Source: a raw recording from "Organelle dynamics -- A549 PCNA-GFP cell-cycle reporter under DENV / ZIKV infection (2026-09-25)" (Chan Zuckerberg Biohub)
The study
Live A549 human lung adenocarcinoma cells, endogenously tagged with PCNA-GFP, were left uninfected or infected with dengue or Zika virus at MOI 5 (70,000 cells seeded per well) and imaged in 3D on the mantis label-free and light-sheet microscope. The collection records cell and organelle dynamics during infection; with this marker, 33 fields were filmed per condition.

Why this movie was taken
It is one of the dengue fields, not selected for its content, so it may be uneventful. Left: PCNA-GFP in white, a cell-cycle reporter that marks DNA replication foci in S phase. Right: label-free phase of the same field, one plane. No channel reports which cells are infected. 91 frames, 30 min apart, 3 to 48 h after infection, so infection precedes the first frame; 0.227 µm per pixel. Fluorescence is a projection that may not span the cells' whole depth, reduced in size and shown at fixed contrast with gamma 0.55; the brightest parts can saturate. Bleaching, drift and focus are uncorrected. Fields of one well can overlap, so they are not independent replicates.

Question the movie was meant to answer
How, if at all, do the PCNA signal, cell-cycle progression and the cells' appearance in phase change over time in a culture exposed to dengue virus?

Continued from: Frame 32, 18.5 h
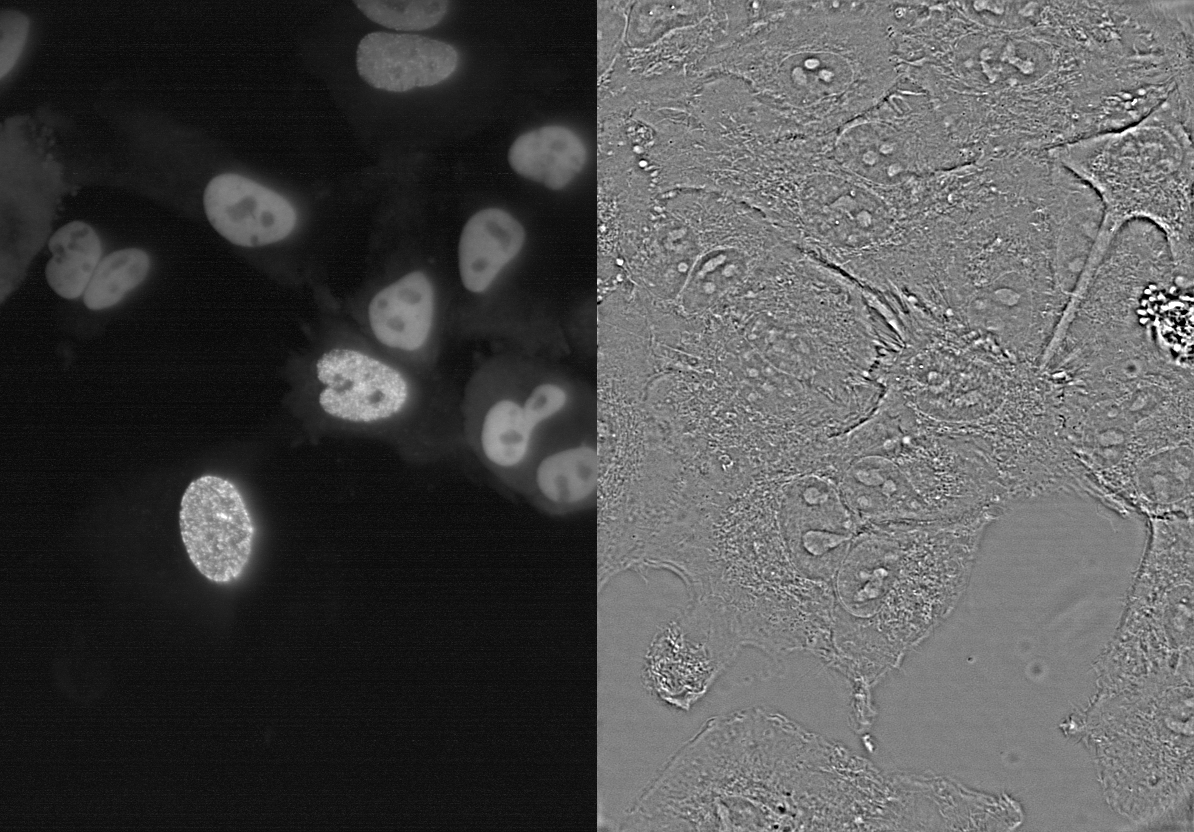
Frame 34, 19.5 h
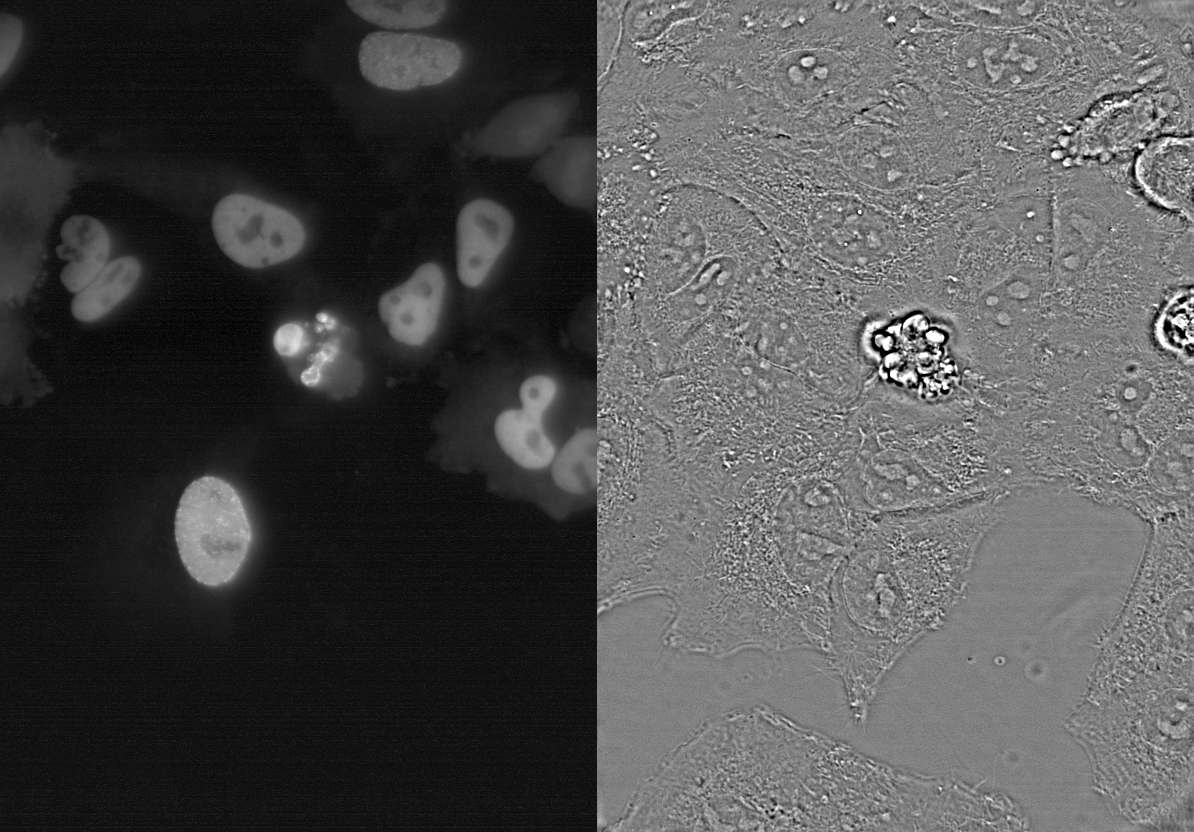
The lower central cell dies, the first marked cell to do so. At 18.5 h it was still an S-phase cell with dense PCNA foci; by 19.0 h it has rounded and blebbed, and PCNA lies in bright nuclear fragments. By 19.5 h it is a cluster of refractile bodies, as in apoptosis. Its contraction at 18.5 h was probably the first step. Death about 5.5 h after foci appeared could reflect replication stress or damage, but dengue, neighbour-derived signals and spontaneous death remain possible.

It was probably not the first death here: the nearly PCNA-dark cell at the field edge, blebbing since about 17 h, tightens into a smooth refractile sphere at 19.0 h instead of respreading.

The right-edge cell instead divides: PCNA fills a rounded mitotic cell at 19.0 h, and two adjoining cells, one blebbing, replace it by 19.5 h. Similar retraction thus preceded opposite fates.

The marginal nucleus loses most foci by 19.0 h, leaving small ones mainly at the rim. It may be finishing S after about 11.5 h, although a similar dimming at 15 h reversed. The other marked nuclei remain intact.

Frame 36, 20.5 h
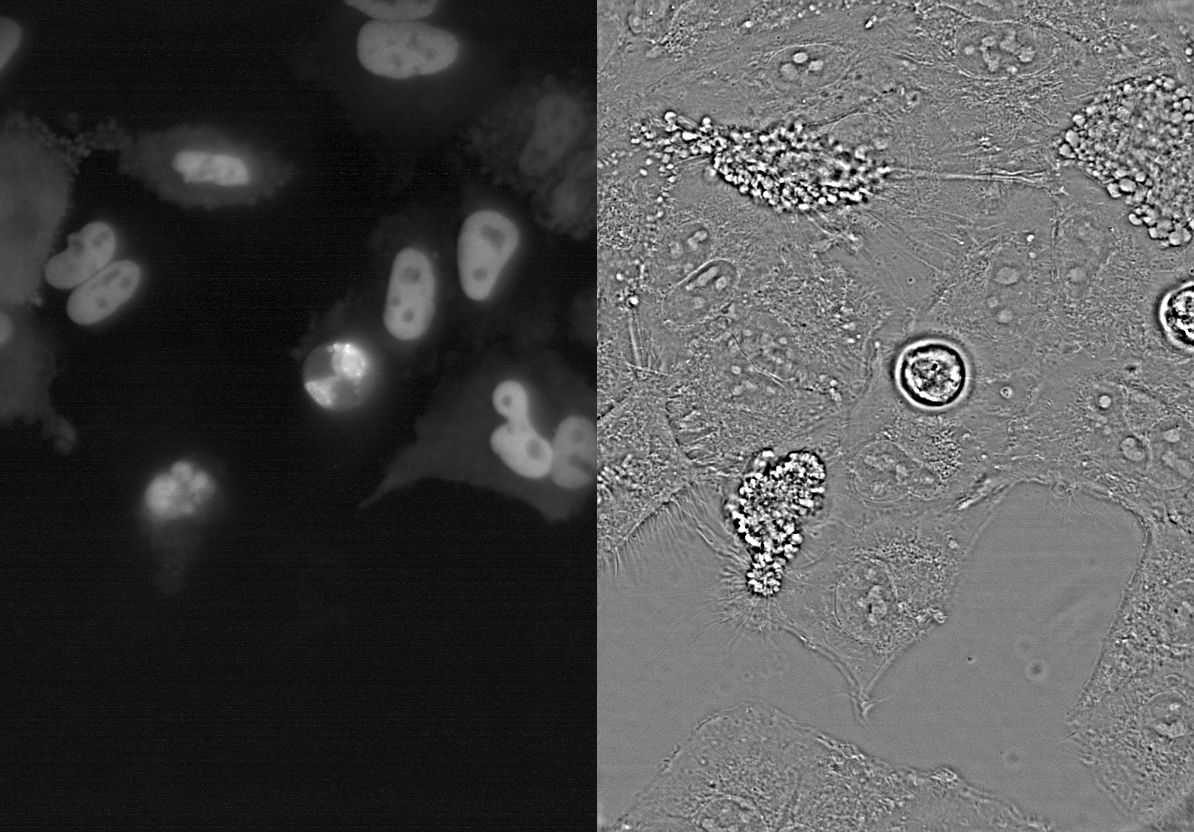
Death now spreads to two more marked cells. The marginal cell collapses at 20.0 h, blebbing on retraction fibres while its nucleus shrinks around bright, crowded PCNA. By 20.5 h the nucleus is a cluster of rounded lobes, as in apoptotic fragmentation, so it never visibly completed S phase. The smooth central partner follows: intact at 20.0 h, by 20.5 h it has blebbed and pulled in. PCNA stays in a shrunken, angular nucleus instead of filling the cell, favouring early apoptosis over mitosis.

That partner never showed replication foci, so replication stress alone cannot readily explain all three deaths. Late infection effects or signals between neighbours are plausible, but infection status is unknown. The lower central cell is now a compact sphere with condensed PCNA masses, the same end state as the dark cell at the field edge.

The upper nucleus loses its last fine speckle at 20.5 h, probably entering G2 about 12.5 h after foci appeared. The newly divided right-edge pair still blebs heavily around dim, indistinct nuclei, so its recovery is uncertain.

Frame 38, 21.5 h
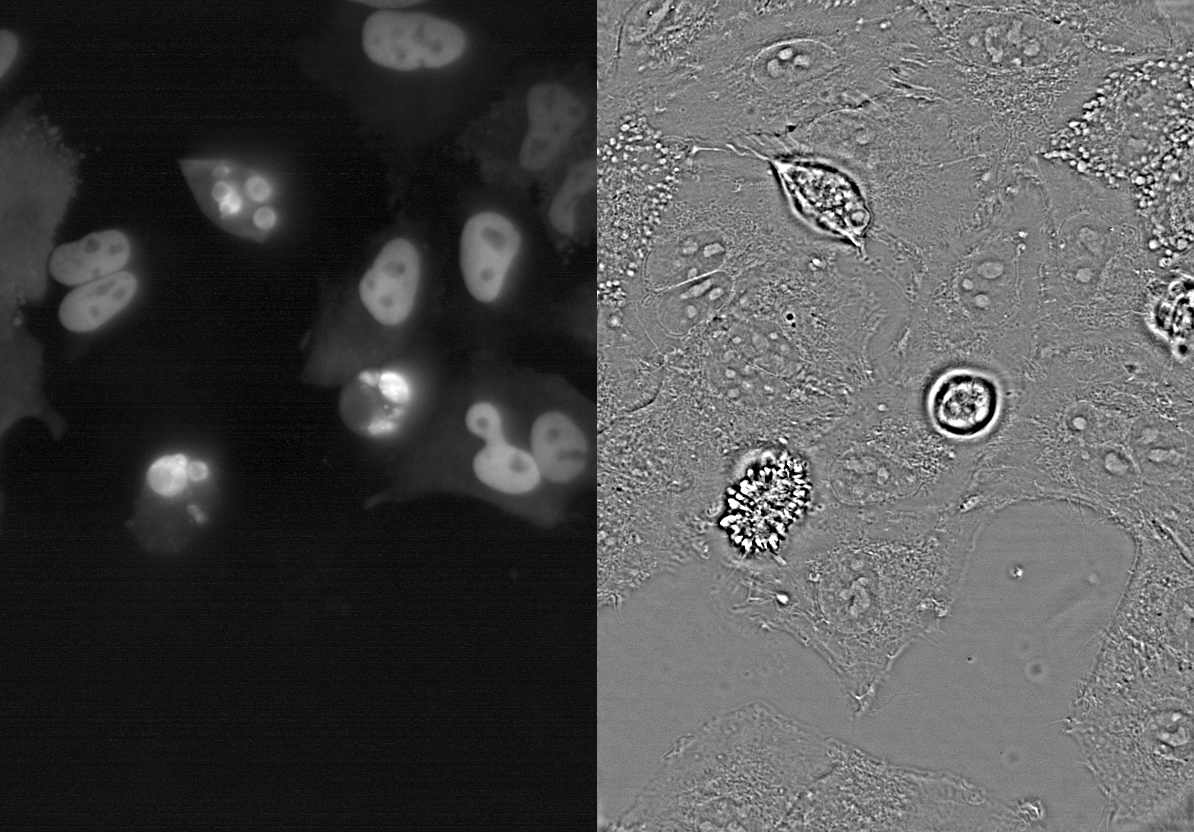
The smooth central partner completes the apoptotic sequence begun at 20.5 h. Its angular nucleus breaks into separate round PCNA-bearing bodies by 21.0 h, while the membrane still blebs. By 21.5 h the blebs are gone and the cell is a compact spindle around those fragments, which confirms death over mitosis. In apoptosis, caspase activity typically drives both the contraction and the nuclear breakup; no caspase reporter is present here. In the marginal cell the lobes gather into one large mass with small satellites as blebbing continues. The first dead cell remains a sphere that retains diffuse PCNA around its condensed masses, so it has not obviously lysed about 2.5 h after rounding.

The right-edge pair recovers: blebs shrink, the cells flatten, and PCNA is clearer in two nuclei, as expected in early G1. Living neighbours extend thin cytoplasm beside the dying cells, keeping the sheet largely closed. No further marked cell visibly starts dying, and dengue's role remains unresolved.

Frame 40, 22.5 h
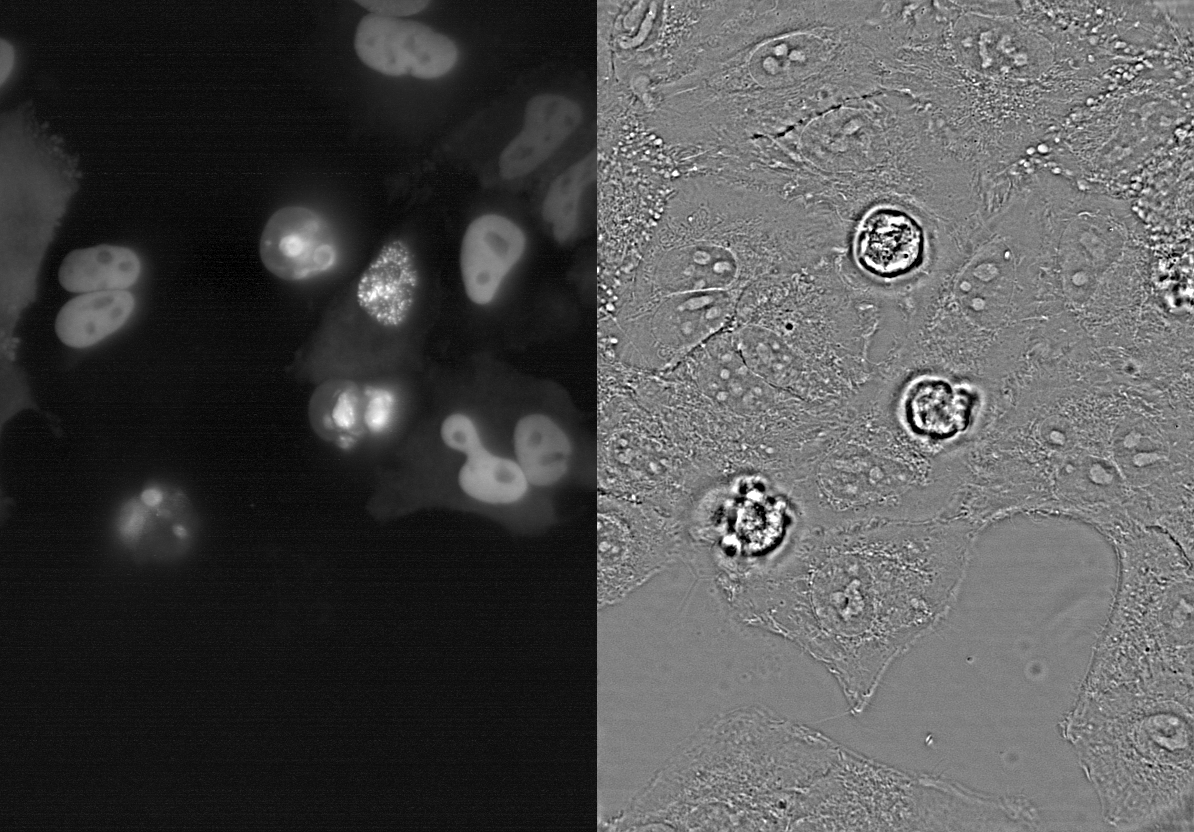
A new S phase begins while the three dying cells go further. The smooth nucleus right of centre, still diffuse at 22.0 h, fills with bright PCNA foci by 22.5 h and contracts, as clamps probably load at many origins. Its position suggests it is a daughter of the upper lobed cell; if so, it spent about 11 h in G1 after mitosis, and its likely sister remains smooth. The dead lower central cell's foci appeared the same way, so this onset alone predicts neither successful replication nor death.

The dead smooth partner loses its anchoring tips and rounds up by 22.0 h. The first dead cell still holds condensed PCNA masses, now regrouped. The marginal cell's fine blebs give way to fewer, larger vesicles, and its PCNA drops sharply by 22.5 h. Leakage through a failing membrane would explain this, although the blurred bodies may have left focus. No new marked cell starts dying, and exposure has not stopped apparent S entry.

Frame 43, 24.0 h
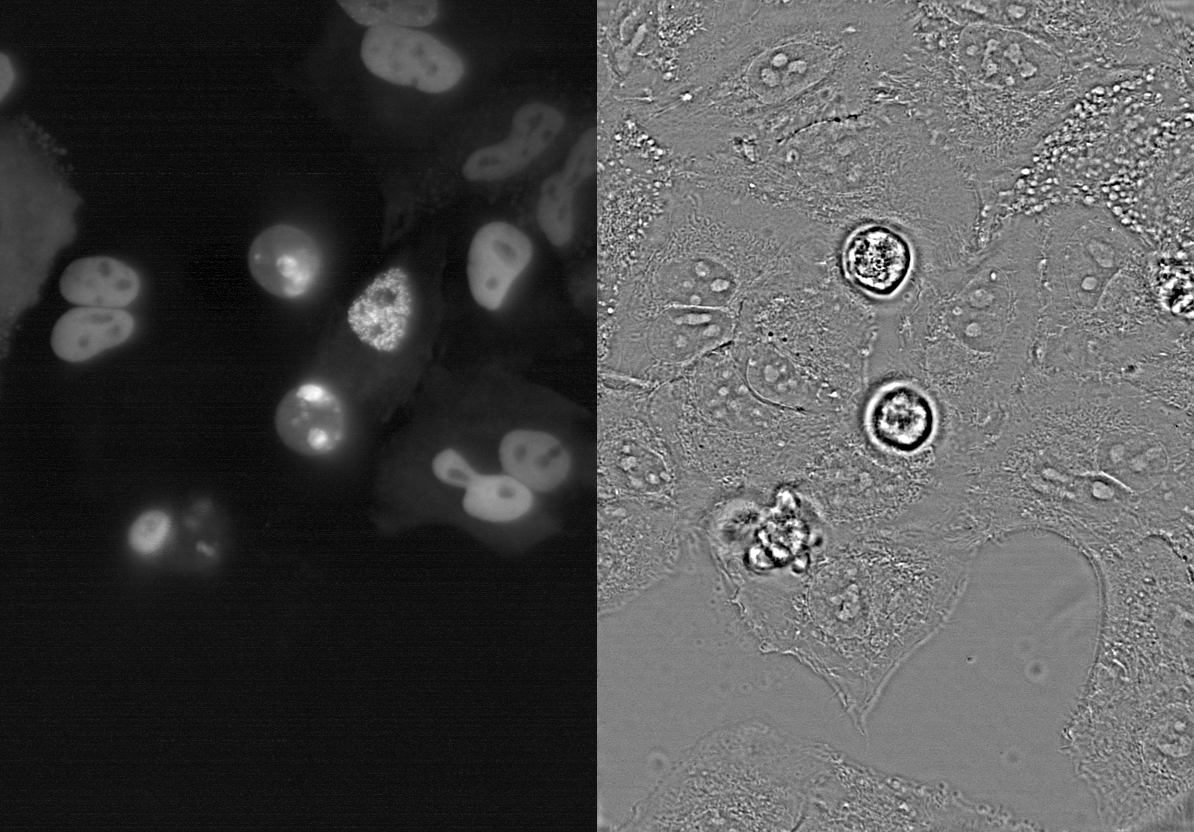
The new S-phase nucleus settles into replication. Its abrupt foci become a dense, fine PCNA speckle by 23.0 h, and by 24.0 h the nucleus is wider with clear nucleolar gaps, as expected if clamps are now spread over many active forks. The marginal and upper nuclei made the same transition, so brief contraction looks like part of S entry here, although replication stress is not excluded.

The marginal corpse splits rather than simply emptying: by 24.0 h it holds a bright PCNA body in a smooth compartment beside a refractile, dim one. I probably overstated leakage at 22.5 h, since at least some PCNA had been out of focus. The first dead cell fuses its lobes into one smooth sphere by 23.0 h; both spheres keep diffuse PCNA, so their membranes probably still hold.

The upper nucleus remains smooth about 3.5 h after losing foci, longer than the earlier 2 h G2s. Near the right edge, a vesicle-rich cell spreads, probably with lipid droplets. No new death begins.

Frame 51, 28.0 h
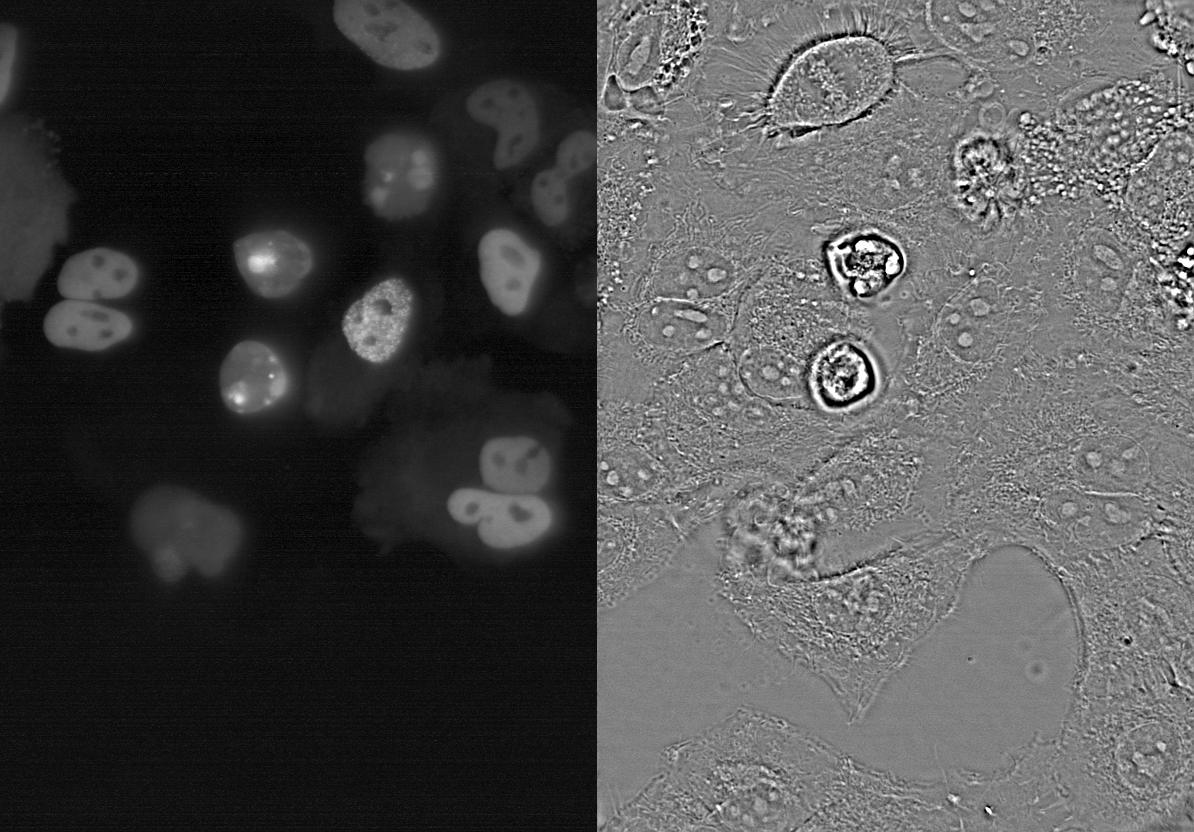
A fourth marked cell dies. The upper nucleus, smooth and intact at 24.5 h, collapses at 25.0 h: its PCNA is packed into a bright crescent in a shrunken, blebbing cell, and by 25.5 h it is a cluster of nuclear fragments that has slipped below its neighbour, which stays intact at the margin. This is the cell that left S phase at about 20.5 h, so it died some 4.5 h after replication ended, without entering mitosis. Earlier G2 phases here took only about 2 to 4 h, so a delayed G2 may have preceded its death.

Division continues nearby: a PCNA-dark cell at the upper margin has rounded on retraction fibres by 28.0 h, with a central band suggesting metaphase. The right-of-centre nucleus still carries fine replication foci about 5.5 h after onset.

The marginal corpse loses most of its condensed PCNA bodies by 24.5 h, then swells, dims and becomes less refractile, as in secondary necrosis, although defocus contributes. The other two corpses stay compact but shift and deform, probably pushed by neighbours. The dumbbell nucleus draws its lobes together without replicating. At 28.0 h a PCNA-dark cell in the upper left corner swells with large vacuoles. Deaths remain scattered, so dengue's role is unresolved.

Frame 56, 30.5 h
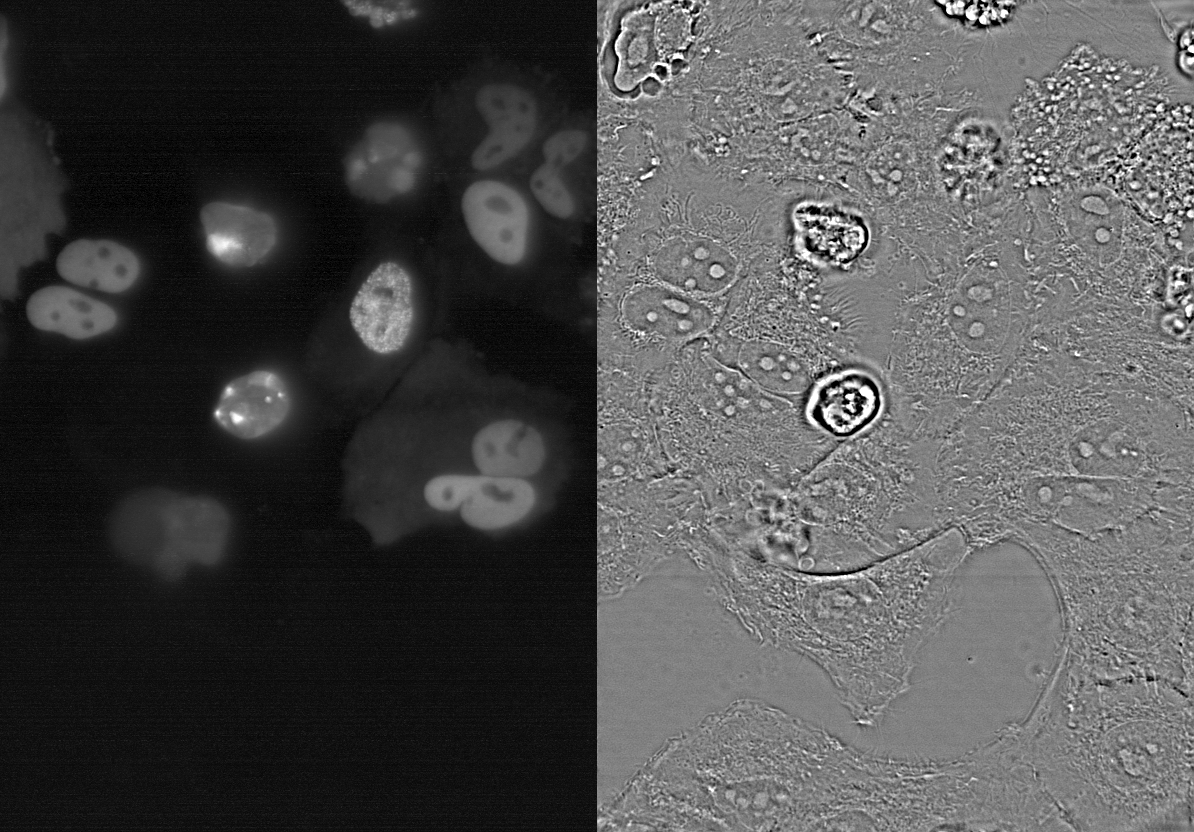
A fifth marked cell dies. The remaining upper-margin nucleus is smooth and intact at 29.0 h, but by 29.5 h the cell has pulled back to the field edge, and at 30.0–30.5 h its PCNA lies in a cluster of small round bodies within a refractile, blebbed mass. This resembles the earlier apoptotic collapses and not a division. Its dense replication foci had gone by 18.0 h, so like its neighbour, which died at 25.0 h, it never visibly divided after leaving S phase; a prolonged G2 before death is possible in both.

The PCNA-dark metaphase cell has flattened by 28.5 h, consistent with completed mitosis. Just below, dark cytoplasm rounds onto retraction fibres at 29.5 h and respreads by 30.0 h, perhaps another division or a brief contraction. In the upper left corner the vacuoles of the dark cell stay enlarged around an intact nucleus, a stress sign that could come from membrane or fluid imbalance.

The right-of-centre nucleus keeps fine replication foci about 8 h after onset, without clear late-S clumps. The lower compact corpse concentrates PCNA into small peripheral bodies, probably as its contents condense further. The dumbbell lobes separate again, so their earlier approach was reversible. Dengue's role remains unresolved.

